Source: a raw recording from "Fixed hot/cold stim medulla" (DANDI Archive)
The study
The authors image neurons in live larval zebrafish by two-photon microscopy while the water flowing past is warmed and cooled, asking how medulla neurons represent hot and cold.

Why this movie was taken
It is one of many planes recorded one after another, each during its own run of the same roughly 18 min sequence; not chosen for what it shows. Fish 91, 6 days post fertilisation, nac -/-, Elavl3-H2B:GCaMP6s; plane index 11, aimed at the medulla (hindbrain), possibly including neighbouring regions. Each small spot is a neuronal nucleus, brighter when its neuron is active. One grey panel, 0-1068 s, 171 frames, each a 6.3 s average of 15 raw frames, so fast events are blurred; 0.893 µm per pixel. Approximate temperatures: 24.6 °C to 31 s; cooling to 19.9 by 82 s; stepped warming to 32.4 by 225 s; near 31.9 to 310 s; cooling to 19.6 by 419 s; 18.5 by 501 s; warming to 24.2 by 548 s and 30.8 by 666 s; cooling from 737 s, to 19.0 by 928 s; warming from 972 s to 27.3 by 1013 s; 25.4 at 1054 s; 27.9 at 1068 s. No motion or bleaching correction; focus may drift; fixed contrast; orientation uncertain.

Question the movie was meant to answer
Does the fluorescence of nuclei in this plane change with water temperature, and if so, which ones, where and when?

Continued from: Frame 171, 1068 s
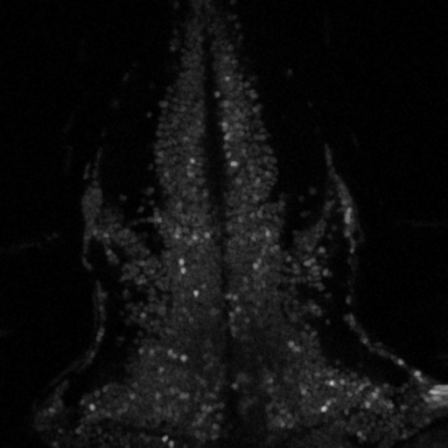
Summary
Larval zebrafish hindbrain neurons probably receive temperature signals relayed from sensory neurons. Here, nuclear calcium rose mainly during cooling. Many medullary, lateral and broad-region neurons were recruited by 69 s, again and most strongly from 352 to 402 s, and again at 867-924 s. The later coolings began recruiting cells while the water was still warm, near 27-29 °C, so falling temperature, or relief from heat, matters as well as cold. When the third cooling nearly stalled (813-870 s) much of the broad-region response lapsed, and it returned once cooling quickened. At 390 and 911 s, dozens of medullary neurons activated nearly together, probably through a shared premotor drive. Most activity faded on the cold plateaus (433-490 s, 936-974 s) and fell faster on warming (501-521 s, 974-993 s). A compact cluster forward of one mid-medullary group lasted longer, but was also briefly bright in hot water (about 264 and 685-729 s). Activity was otherwise sparse on the hot plateaus, apart from a caudal paramedian row. Warming was punctuated by sudden tissue movements (157, 214, 653 and 1005 s), probably swim attempts. By 1068 s, at 27.9 °C, few nuclei were bright.

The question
Partly. Many nuclei change with temperature, and recruitment by cooling is clear: it recurred over three coolings and is best seen at 352-433 s and 867-911 s, in steadier planes. It involves both mid-medullary groups, caudal paramedian cells, lateral groups and the broad region. The lapse at 813-870 s and the fading on cold plateaus favour sensitivity to cooling rate, or adaptation, over cold level, and dim neighbours argue against reporter brightness alone. Heat responses are weaker: the caudal row (251-314 s) reappeared in a similar plane at 697-710 s but was gone by 722 s in water still hot. Paired broad-region clusters that looked warming-responsive began to brighten before warming and also lit up on a cold plateau (452 s); a lateral broad-region group (521-534 and 986-993 s) remains a warming candidate. Cold level, cooling rate, adaptation and swimming remain entangled. The sampled depth also shifted along with the thermal schedule, so different cells were seen in different thermal phases, which prevents complete cell-by-cell tracking.

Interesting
1. Near-synchronous medullary bursts at 390 and 911 s began near 23 and 20.6 °C and faded within roughly 20-25 s. In runs of nearly the same sequence in three other planes of this fish, no such step occurred at 390 s, and only the neighbouring plane showed a weaker one at 911-917 s. The bursts are therefore not tightly locked to temperature, although other planes sample other cells; swim commands favoured by accumulated cooling are a good guess. I am confident in the events, not their cause. Tail electrophysiology during faster imaging, with many repeats and constant-temperature controls, would test this.

2. The tissue jumped at about 157-163, 214 and 653-660 s in this plane and in three other planes of the same fish. Such repeatable timing suggests that warming ramps evoke vigorous swim attempts, though expansion of the preparation or a change in flow could move it too. Confidence is high that the jumps recur, low for the cause. Tail recording, and the same ramps in a paralysed fish, would separate these.

3. The caudal paramedian medulla, mainly on one side, holds a heat-associated row (251 s) and a cooling-associated column (371 and 905 s). Opposing signals may converge there on separate neurons. Confidence is moderate for the two patterns, low for true asymmetry, since a tilted plane could produce it. Registered volumetric imaging in several fish would decide.

4. Thin rows of nuclei at the lateral borders look brighter at 433 and 905 s than at 0, 251 or 1068 s. They could be peripheral sensory cells responding to cold, or cells whose reporter simply brightens when cold. Their identity is uncertain. Ganglion markers and a calcium-insensitive nuclear reporter would distinguish these.

